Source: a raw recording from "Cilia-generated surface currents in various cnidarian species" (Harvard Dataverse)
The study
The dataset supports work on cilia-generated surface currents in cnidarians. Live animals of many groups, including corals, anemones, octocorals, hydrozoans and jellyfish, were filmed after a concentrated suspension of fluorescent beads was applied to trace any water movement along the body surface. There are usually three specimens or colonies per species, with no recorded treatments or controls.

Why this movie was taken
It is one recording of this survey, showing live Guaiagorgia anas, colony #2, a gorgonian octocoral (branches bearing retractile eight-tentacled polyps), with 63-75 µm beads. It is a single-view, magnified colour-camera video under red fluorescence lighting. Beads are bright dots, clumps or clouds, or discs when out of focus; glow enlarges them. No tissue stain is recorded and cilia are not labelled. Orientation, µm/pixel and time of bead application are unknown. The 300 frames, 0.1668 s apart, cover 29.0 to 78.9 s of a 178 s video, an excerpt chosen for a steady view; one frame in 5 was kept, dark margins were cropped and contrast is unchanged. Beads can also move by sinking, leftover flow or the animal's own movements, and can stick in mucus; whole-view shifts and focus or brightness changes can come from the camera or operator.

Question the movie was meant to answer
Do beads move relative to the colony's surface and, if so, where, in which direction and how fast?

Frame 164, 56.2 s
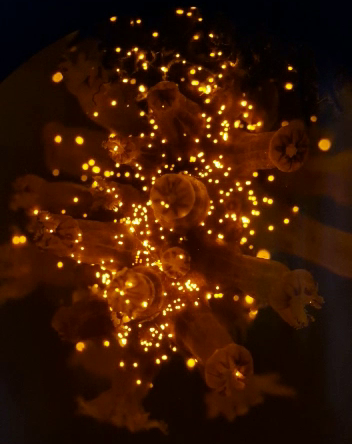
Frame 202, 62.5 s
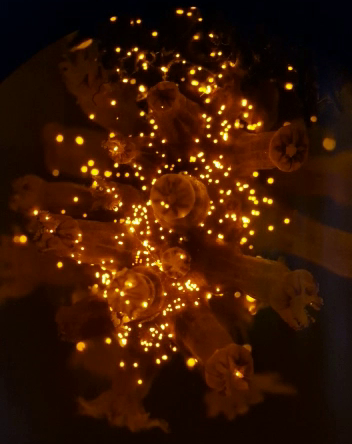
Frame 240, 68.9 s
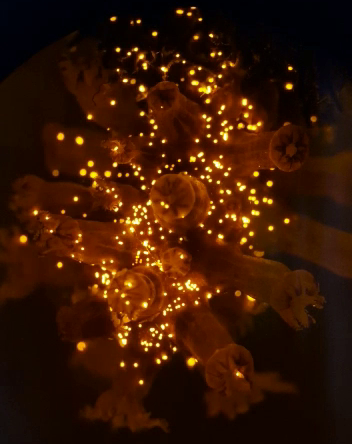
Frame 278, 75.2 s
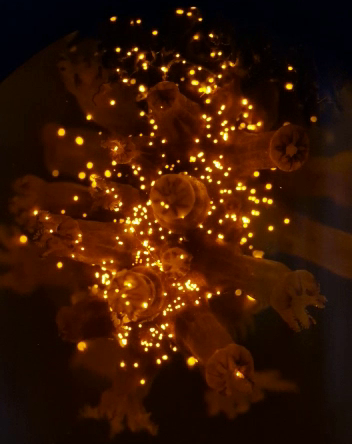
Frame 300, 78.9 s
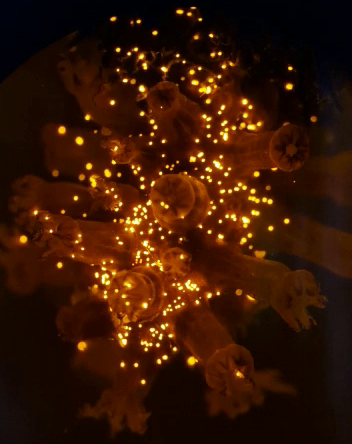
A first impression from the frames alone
One tiny sharp speck appears to cross the column against the outer stream, then make a wide U-turn and join it. Notes 12 and 14 treat two specks separately: one crossing the upper-right column against the stream (64-69 s), one leaving near the oral end (about 75-79 s). In the close-ups a point at 66.0, 70.2, 71.7, 74.6, 75.2, 75.9, 77.4 and 78.9 s fits one smooth path: across the column into the gap, a bend near 75 s, then outward with the stream. Speed falls gradually from roughly 0.15 to 0.1 head widths per second. A coherent return layer would therefore lie in front of the column, opposite to the defocused discs behind it. Inference: this could be passive recirculation round a bluff polyp or a near-surface flow driven by ciliated epithelium. The speck looks much smaller than the resting beads, so it may follow weak flow better than they do.

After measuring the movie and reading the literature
Drifting speck curves around a coral polyp
One tiny particle drifted past a gorgonian polyp and bent round its closed end, and two other specks left by nearly the same way, which points to weak water movement whose cause was not tested.

Octocoral polyps are thought to rely on outside water movement rather than on beating surface cilia. The first reader saw a tiny speck cross a polyp column, make a wide turn below its closed oral end and leave with the outer stream.

The deciding tests could not be run: no animal-free dish, dead or arrested colony, lamp control or second focal plane is available. What is seen is the path; its cause is inferred.

The speck is there: one particle, in 1 of 3 movies. I followed it from frame 153 to 300, and a blind linker found the same path. It vanishes only in the glare of two resting beads and reappears where expected, with no other mover near the second. It turns about 129 degrees in the reported window and 168 degrees overall, keeping 34-40 px from the centre of the polyp head. Speed drops from 6.1 to 4.1 px/s, mostly at the bend. The path is measured frame by frame, so projection did not make it, though a flat view hides its depth and the excerpt ends before any loop closes.

Two other specks left by nearly the same way, one meeting the path to 0.3 px and one passing 6 px away, with somewhat different headings. More widely, 44 of 71 nearby pairs separated in time agree in direction, and 19 of 26 among small specks, against 23% of distant pairs. Five of 71 are opposed. This favours water flow over a swimmer without proving it.

The layered reading is weaker. The opposite limbs are separated sideways, so no front and back layers are needed. The speck comes into focus along its path, so it moves in depth, but its later rise in total light complicates this.

A wake eddy is very unlikely at a Reynolds number of about 0.03 (inference). Surface cilia are unlikely because the source paper reports none in Guaiagorgia. In colony 3, particles clear of the animal move in fast broad arcs, so dish-scale flow occurs in this set-up. I favour background circulation from pipetting or lamp convection, at about 75%.

The time course does not settle which. In the gap three specks slow in turn, 8.9, 6.6 and 4.0 px/s, as leftover flow would. Across the colony later tracks are faster in 31 of 53 pairs.

The nearest known work I opened is on passive recirculation in gorgonian flow models, at far higher speeds. What remains new is one live, slow example. It is real but probably ordinary, and a caution that free particles can trace tidy curves beside an animal reported to lack surface cilia.

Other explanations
- Animal-driven flow without surface cilia (gastrovascular exchange, slow polyp movement): about 7%. For: no colony-wide decay; the paper reports gastrovascular cilia. Against: the column registers within 0.2 px and the oral end looks closed. Not tested directly.
- Swimming organism or self-propelled particle: about 6%. For: colour and size differ from the beads; the other specks' paths are similar, not identical. Against: smooth path and 0 of 26 opposed small-speck pairs.
- Surface cilia of the polyp: about 5%. For: near-constant distance from the head. Against: the species is reported unciliated; distance to tissue in depth is unknown. No arrest test.
- Two specks joined at a bead crossing: about 4%. Against: timing and position continuity and no other mover within 15 px.
- Inertial wake eddy behind a bluff polyp: about 2%. With the glow-enlarged bead (about 6 px) as 69 um the scale is at least 11 um/px, speed about 70 um/s, head about 0.5 mm and Reynolds number about 0.03, far too low for a separated wake (inference plus established knowledge).
- The reader's stacked return layer is not an exclusive rival and is not shown: the inward limb (x about 255) and outward discs (x > 305) are about 50 px apart sideways, so opposite directions need no depth layering.

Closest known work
Nearest opened: PMC10038146 (passages): flow past gorgonian branch and polyp models, with passive recirculation downstream at Reynolds number about 10 and above. Same geometry and idea; it uses imposed flow at a Reynolds number some hundreds of times higher. What is left as new is only one live example of a curved drift path at very low speed, with no cause shown.
- PMC13111671 (opened, passages and Methods): same animals and dataset; reports no surface current and no surface cilia; does not describe this path.
- PMC7200650 (opened, passages): ciliary vortices 200-500 um wide in the stony coral Porites, absent when cilia are arrested. Similar look, ciliated animal, and has the control missing here.
- PMC13319206 (opened, passages): ciliary vortices at black coral polyps; a ciliated hexacoral.
- PMC12377810 (abstract only): flow toward pulsating octocoral polyps.
- PMC8478152 (abstract only): laser-induced convection disturbing particle tracks at another scale.

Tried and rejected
- View drift, duplicate frames and a false join at 69-72 s: tested and rejected.
- Leftover flow tested by decay: supported in the gap (3 of 3 specks in order), not over the colony (22 of 53 pairs slower later); unresolved.
- First pair count (75% of 129) included pairs close in time, which may be pieces of one particle; replaced by the stricter 44 of 71.
- Same motif in colonies 1 and 3: 0 of 2, with a linker that does find the main speck.
- The bead passed at f260 itself creeps from (271.1,174.9) at f1 to (268.1,186.1) at f280; sliding and tissue motion cannot be separated, so nothing is drawn from it.
- Projection and excerpting: the path is measured frame by frame, not only in projections, and one frame in 5 cannot create it at about 1 px per kept frame. The image is a two-dimensional view, so the plan shape may differ from the true path, and the excerpt ends before any closing of the loop.
- Literature searches for octocoral surface cilia or similar paths gave nothing closer.

